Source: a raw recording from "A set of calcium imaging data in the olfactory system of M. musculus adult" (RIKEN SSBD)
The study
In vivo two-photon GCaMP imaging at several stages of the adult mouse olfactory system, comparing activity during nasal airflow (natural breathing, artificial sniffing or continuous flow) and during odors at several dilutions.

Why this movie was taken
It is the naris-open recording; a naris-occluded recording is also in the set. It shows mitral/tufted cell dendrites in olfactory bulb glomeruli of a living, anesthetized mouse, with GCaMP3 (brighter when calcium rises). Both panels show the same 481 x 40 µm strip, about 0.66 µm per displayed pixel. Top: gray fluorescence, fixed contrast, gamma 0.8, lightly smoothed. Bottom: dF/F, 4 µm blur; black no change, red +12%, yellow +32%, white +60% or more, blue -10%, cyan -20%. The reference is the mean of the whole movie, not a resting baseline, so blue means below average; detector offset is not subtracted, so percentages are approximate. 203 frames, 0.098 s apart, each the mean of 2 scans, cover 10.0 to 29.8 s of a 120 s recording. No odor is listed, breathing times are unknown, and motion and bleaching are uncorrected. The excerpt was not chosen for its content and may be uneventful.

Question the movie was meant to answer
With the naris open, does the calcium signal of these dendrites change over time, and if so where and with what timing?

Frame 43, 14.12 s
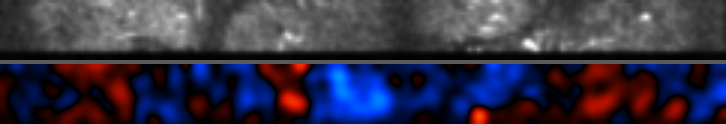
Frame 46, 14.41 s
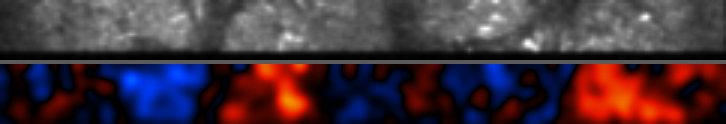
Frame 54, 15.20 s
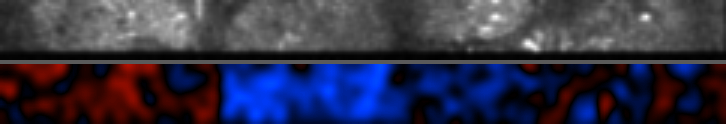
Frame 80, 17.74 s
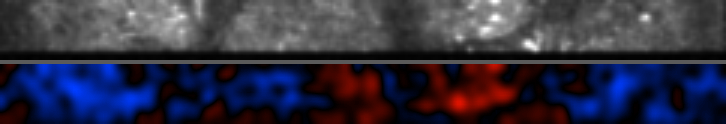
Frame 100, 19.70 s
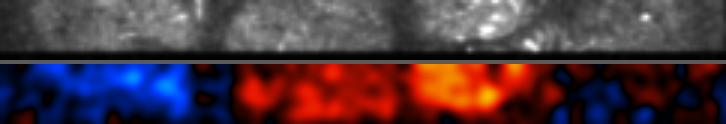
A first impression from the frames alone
One apparent glomerulus holds two compartments: the far half carries the 2.8 Hz beat and the near half barely does. Seen: the far half is raised alone, with a sharp edge inside the tuft, at 28.04, 26.37 and 29.80 s, and is low alone at 14.12, 15.59 and 22.94 s. It pulses about every 0.35 s, while the near half mainly follows slower rises shared with it. Known: dendrites in one glomerulus normally share axons of mostly one receptor type, so a stable internal border is unexpected. Inference: these are two abutting glomeruli with no visible gap, or one glomerulus with uneven axonal input or inhibition. Either way, averaging the whole tuft would hide the beat.

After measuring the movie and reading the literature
One apparent glomerulus, two sides, one pulsing
In one living mouse's smell centre, one of the seemingly continuous dendrite clusters has a fixed internal border: with the nostril open one side pulses strongly at about 2.85 times a second and the other only weakly, and with the nostril blocked the pulse is gone and the two sides mostly rise and fall together.

First, what cannot be tested here: no z-stack, axon label, breathing trace, second field or repeat recording exists, so the cause of the split and its dependence on airflow rest on one tuft and 20 s per state.

The second tuft in this strip looks like one glomerulus, with no dark gap across it. Its activity says otherwise. In 6 of 6 quoted far-alone frames the far half moves by 10-18% while the near half stays within 4% of its mean. The far half beats at about 2.85 Hz, four to five times more strongly than the near half, in 4 of 4 quarters. The step lies at x 300-330, about 20 um wide, and keeps its place. The same split test applied to every tuft finds a division in 2 of 4: tuft 2 (0.43) and tuft 4 (0.41), against 0.82 and 0.78 in tufts 1 and 3. The near half does beat weakly and has its own slow rises, which narrows the first reader's account.

Motion, bleaching and display do not explain it. In the occluded movie of the same field, motion near 2.65 Hz is as large or larger and there is no beat. There the two halves correlate at 0.82-0.85, while the other 14 tuft-zone pairs lie between -0.20 and 0.39. Two wholly unrelated glomeruli should not do this; the zones of tuft 4 stay at 0.0.

Measurements against a large airflow effect on slow coupling: without the few largest shared events the slow correlations are 0.60 open and 0.76 occluded; one-sided events are 3 of 11 open and 3 of 13 occluded; 5 s windows overlap; permutation p is only 0.043 or 0.019 on blocks within single recordings; and the far half matches slightly less well between movies (0.84 against 0.90 near) and is 10% dimmer, so a depth change is not excluded.

Seen: a fixed border, and a mostly one-sided beat that is absent under occlusion. Inferred: sensory input differs across the border, because two glomeruli abut or one is unevenly innervated, with partial coupling in the bulb. The nearest paper opened reports microdomains in about 5% of glomeruli in sensory axons with odours (PMC6265328). What is left as new is the output-dendrite view of such a domain in an airflow rhythm. It is a new case of a known kind; the probable source paper could not be opened.

Next: map near-far coherence over both full 120 s recordings, repeat open-occluded-open at a verified depth, and take a z-stack with labelled axons.

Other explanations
1. One glomerulus with one receptor, its sister M/T dendrites sorted in space or locally inhibited. For: occluded tuft 2 splits no more than tuft 1 or 3 (0.89 vs 0.91 and 0.70). Against: stepped border and 2 of 11 near-only events when open. About 0.18.
2. Depth differs between movies, as the cause of the open/occluded difference only. High-pass image match is 0.90 near and 0.84 far (tufts 3, 4: 0.92-0.95), and the far half is 10% dimmer occluded while near is unchanged. So the far half matches slightly less well, and a small depth change is not excluded. About 0.2-0.25.
3. Chance or brain state, as cause of that difference only. For: without the 2 (open) and 3 (occluded) largest shared events, slow r is 0.60 vs 0.76; one-sided events are 3 of 11 open and 3 of 13 occluded; 5 s windows overlap. Against: raw r without those events 0.45 vs 0.70; block permutation one-sided p 0.043 (4 blocks) and 0.019 (8 blocks), blocks of one recording each, not replicates. About 0.3.
4. Motion or display as source of the beat. Jitter near 2.65 Hz is larger occluded with no beat. Below 0.03.

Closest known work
Nearest: PMC6265328 (opened in passages). Contiguous functional microdomains inside one glomerular outline, 4.8% of active glomeruli in OMP+/- and 4.8% in OMP-GCaMP3 mice, 24.7% in OMP-/-; traced to co-innervation. Same: fixed domains in one outline. Differs: sensory axons and odours. Left as new here: the domains seen in M/T dendrites, as a difference in airflow beat, with an occluded comparison.
PMC7378796 (opened in passages): respiration locking and phases of OSN glomeruli and M/T cells; no subglomerular map in passages read.
PMC6597857 (opened in passages): sister tufted cells differ in inhalation-linked timing; odour-evoked, no border.
PMC5890244 (opened in passages): sister M72 M/T cells differ by ligand.
PMC3166066 (opened in passages): nerve block leaves M/T firing; cites naris closure uncoupling it from respiration. In its own data nerve block did not abolish respiratory locking, unlike the beat here.
PMC6325062 (opened in passages): each mitral cell joins one nearby glomerulus whatever its receptor.
PMC13116878 (opened in passages): basal glomerular activity partly airflow-driven.
Not opened: Iwata 2017; Wachowiak 2004.

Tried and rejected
- Motion as the beat's source: rejected. Regressing jitter plus quadrature cuts the far beat from 4.29 to 1.83%, but removes any breathing-locked signal, so it is not decisive.
- Bleaching/saturation: 3% and 0.03%.
- Beat alone as reason for low near-far r: rejected, the slow band splits too. Tuft 1's parts split only raw (0.62; slow 0.86).
- Far slow residual as beat envelope: weak, r 0.13-0.19.
- Fully unitary occluded tuft: not shown; 3 of 13 far-only events.
- Border in the occluded movie taken alone: not above tufts 1 and 3.
- Propagating wave: zero lag in both movies.
- Processing as source: smoothing blurs borders and cannot make one; the whole-movie mean reference only rescales each pixel; gamma was inverted, offset unknown, so percentages are approximate but correlations are not affected by it. Averaging 2 scans gives Nyquist 5.1 Hz, so aliasing of a faster rhythm (about 7.3 Hz) is untested; it would not create a spatial border. The 20 s excerpt limits every open/occluded comparison. The full 120 s was unavailable.

